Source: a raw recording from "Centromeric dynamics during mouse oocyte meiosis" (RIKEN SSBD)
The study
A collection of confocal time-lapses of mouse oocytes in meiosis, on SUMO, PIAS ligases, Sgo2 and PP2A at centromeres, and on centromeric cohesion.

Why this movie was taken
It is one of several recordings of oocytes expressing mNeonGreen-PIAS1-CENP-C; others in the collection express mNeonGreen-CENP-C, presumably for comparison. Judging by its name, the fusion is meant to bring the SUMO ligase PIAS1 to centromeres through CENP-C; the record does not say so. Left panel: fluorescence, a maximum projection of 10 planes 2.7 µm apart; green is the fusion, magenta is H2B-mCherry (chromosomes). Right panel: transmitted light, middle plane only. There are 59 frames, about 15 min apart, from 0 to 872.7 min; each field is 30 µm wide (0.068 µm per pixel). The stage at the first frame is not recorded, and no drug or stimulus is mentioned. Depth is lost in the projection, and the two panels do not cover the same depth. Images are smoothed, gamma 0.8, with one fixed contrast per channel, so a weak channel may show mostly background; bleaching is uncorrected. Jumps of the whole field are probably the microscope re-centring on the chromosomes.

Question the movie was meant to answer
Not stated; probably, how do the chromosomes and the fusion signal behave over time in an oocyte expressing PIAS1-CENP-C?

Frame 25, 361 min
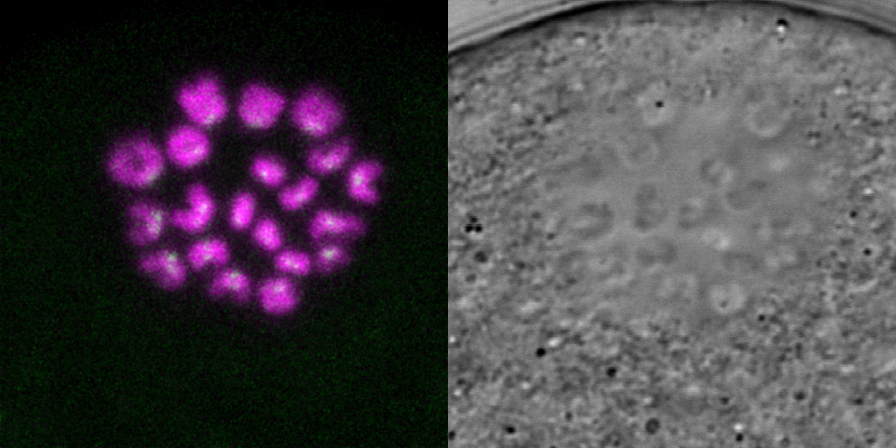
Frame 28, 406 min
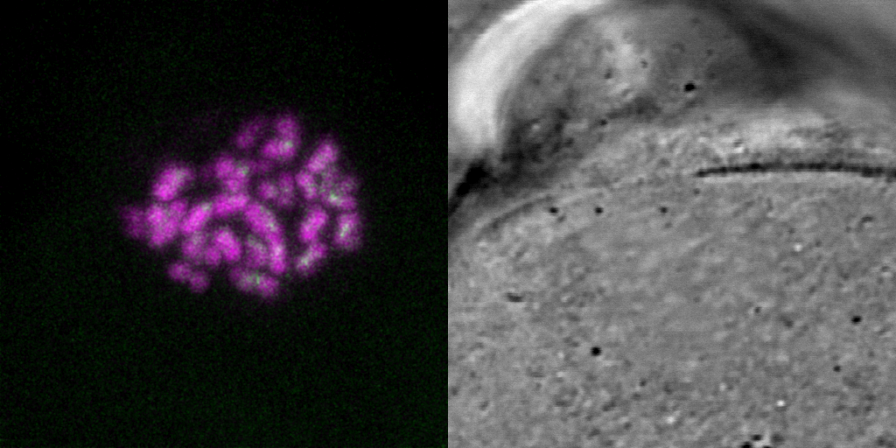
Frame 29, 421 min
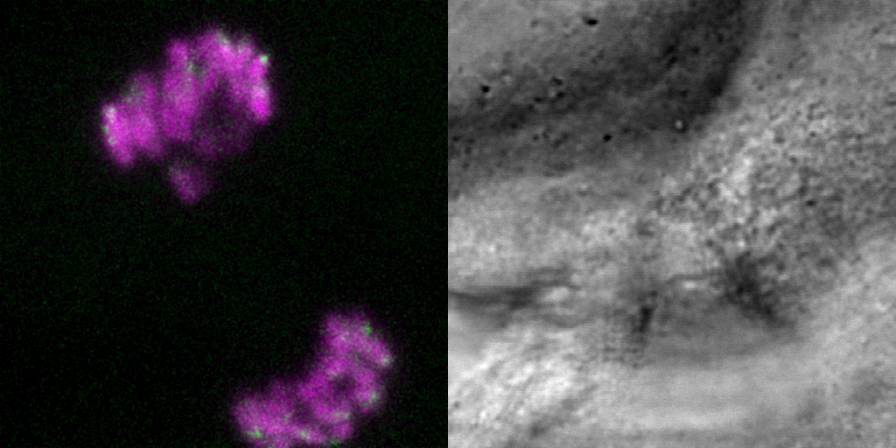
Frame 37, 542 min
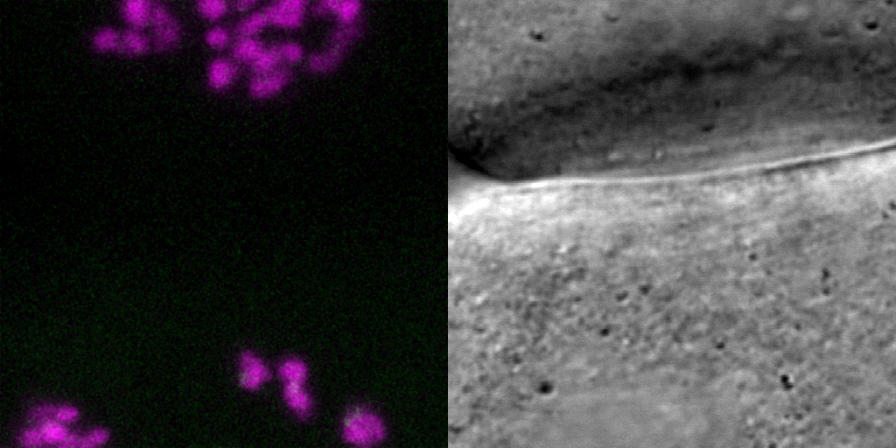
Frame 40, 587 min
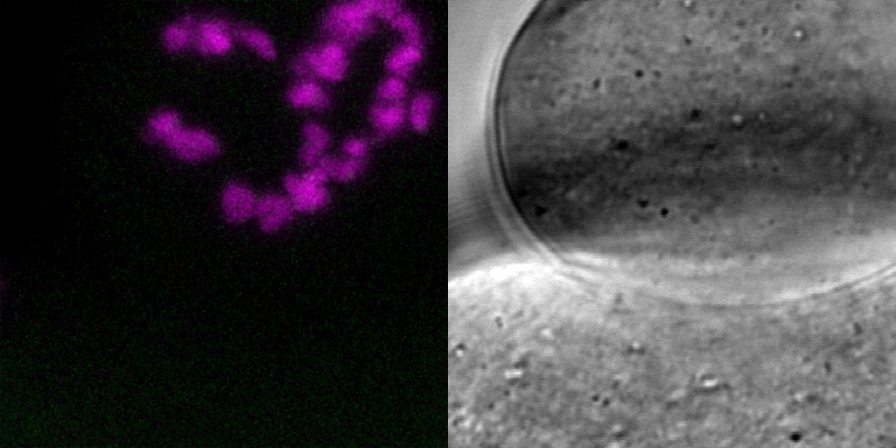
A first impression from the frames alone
The two sister products of anaphase I lose the centromeric fusion at different times. Seen: at 421 min both sets carry similar fusion foci on their poleward faces. By 466 min the polar-body set has about a third of the oocyte's signal although its H2B is nearly as bright, and by 512 min it is near background while oocyte foci remain. Both sets share the same exposure, so uniform bleaching does not explain it. Inference: the polar body may stop replenishing the fusion, degrade it, or inherit less mRNA or chaperone. Earlier comparison notes say two CENP-C-only oocytes did not show this order. Depth remains a rival explanation, since H2B and a weak small focus are lost differently between planes 2.7 µm apart.

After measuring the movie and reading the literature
Polar body loses the PIAS1 centromere tag first
In one mouse egg, the chromosomes put into the small discarded cell lost an artificial, SUMO-ligase-bearing centromere protein faster than the chromosomes kept by the egg; why is untested, and only this one egg of its kind could be compared.

The decisive tests of cause cannot be run here: raw planes, photobleaching, translation or proteasome block, and ligase-dead fusion are absent, and no second PIAS1-CENP-C oocyte shows both chromosome sets adequately (0 testable of 3 others). What follows concerns one oocyte.

At anaphase I one chromosome set enters the polar body and the other stays in the oocyte. In this cell both begin with similar mNeonGreen-PIAS1-CENP-C, and the polar body loses it faster. Transmitted light identifies the sets. Green over H2B, after reversing the gamma, is 0.25 (polar body) against 0.33 (oocyte) at 421 min, 0.065 against 0.23 at 466 min, and 0.025 against 0.10 at 512 min. The order holds without dividing by H2B. Half-times are about 18 and 47 min. Synthetic foci of oocyte strength would have been detected in the polar body. The oocyte fades as well, so this is a difference in rate. Foci are equal in one heavily cropped frame (527 min) and nearly equal by about 675 min.

Could the projection have made this? Planes 2.7 µm apart can miss foci, and polar-body H2B is less sharp at 497 min, though similar from 512 min. But polar-body H2B is as bright or brighter, diffuse green falls with the foci, and the offset lasts beyond the cropped frames. Projection is unlikely to be the whole cause; only raw planes can exclude it.

Two of two CENP-C-only controls keep polar-body foci, but neither is clean. In L21 overall signal is higher in the polar body for the three comparable frames, while foci relative to H2B are lower in two of the three, with increasing cropping. In L18 cell identity is inferred, and the presumed polar body is lower early and slightly higher later. So absence in controls is indicative only, and expression levels may differ.

The best reading is a short-lived fusion that the polar body replaces less or destroys faster. My cytoplasm measurement does not settle it: polar-body cytoplasm dims, but the oocyte-region value itself rises from about 2.5 to 6 between frames 29 and 31, so geometry matters. Published work makes the idea plausible: new translation is absent on the polar-body side of the midbody cap (PMC10654508), and PIAS1 is a proteasome target in human cells, although mostly in a small modified fraction (PMC5703878). Leakage or a different cell-cycle exit remain open.

The record has no results text, and the source paper was not accessible. What remains new is only the order of loss between sister sets in one oocyte, possibly an ordinary consequence of an unstable overexpressed protein.

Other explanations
1) Depth, focus or projection (about 18%). For: maximum projection with 2.7 µm steps can miss small foci; the PB moves in depth; H2B sharpness is lower in the PB at f34; the cytoplasm signal shifts with geometry. Against: PB H2B as bright or brighter, sharpness similar from f35, diffuse signal falls too, offset persists f31-46. A green-only loss of 3-4x is unlikely but needs raw planes to exclude. 2) PB dying or leaking (about 14%). For: PB-region cytoplasm dims; later shape change. Against: discrete chromosomes and an intact-looking outline at 587-647 min. 3) Different cell-cycle exit, with earlier release of anaphase-loaded diffuse fusion in the PB (about 12%). For: control chromatin also sheds strong diffuse signal (L21, 0.69 at f30 to 0.31 at f31). Against: by overall G/R the L21 control PB sheds it later; PB foci in the main movie vanish as well. 4) Bleaching (about 3%). For: uncorrected, and foci decline throughout. Against: both sets share the exposure; could matter only together with unequal replenishment. 5) Frame-edge cropping of poleward foci (about 3%): affects f30-32 and the oocyte at f33 and f36, not the offset at f34-35 and f38-46.

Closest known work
Nearest opened: PMC10654508 (passages read), mouse oocyte midbody cap: nascent translation on the egg side, absent on the PB side, leaking when the cap is disrupted. Same: oocyte/PB asymmetry in new protein at telophase I. Differs, and left as new: a centromere fusion on the two sister chromosome sets followed over time, in one oocyte. PMC5703878 (opened): PIAS1 targeted by RNF4 to the proteasome in U2OS cells; total PIAS1 little changed because only a subset is modified, which weakens it as an explanation of near-complete loss. PMC8013787 (opened, passages): mouse oocytes with mNeonGreen-Sgol2 and CenpC, on meiosis II; no PB comparison in passages read. PMC10721191 (not opened, abstract only): Drosophila prophase CENP-C.

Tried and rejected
Whole-frame means (mix the two cells). Frame 30 PB foci (644-pixel rim). Frames 48-59 for PB/OO comparison (oocyte mostly out of view, both near floor). First focus-injection test at 5-20 units barely moved the score at most (10.6 to 12.5), so too weak; repeated at oocyte strength. PIAS L21 as a replicate: sets never adequately in view together while foci persist; oocyte foci masked by bright cytoplasm (21-24 around the set). Cytoplasm dimming as evidence of PB supply: demoted, because the oocyte-region value also changes two- to threefold between f29 and f31. Absolute brightness across movies: contrast is set per movie.

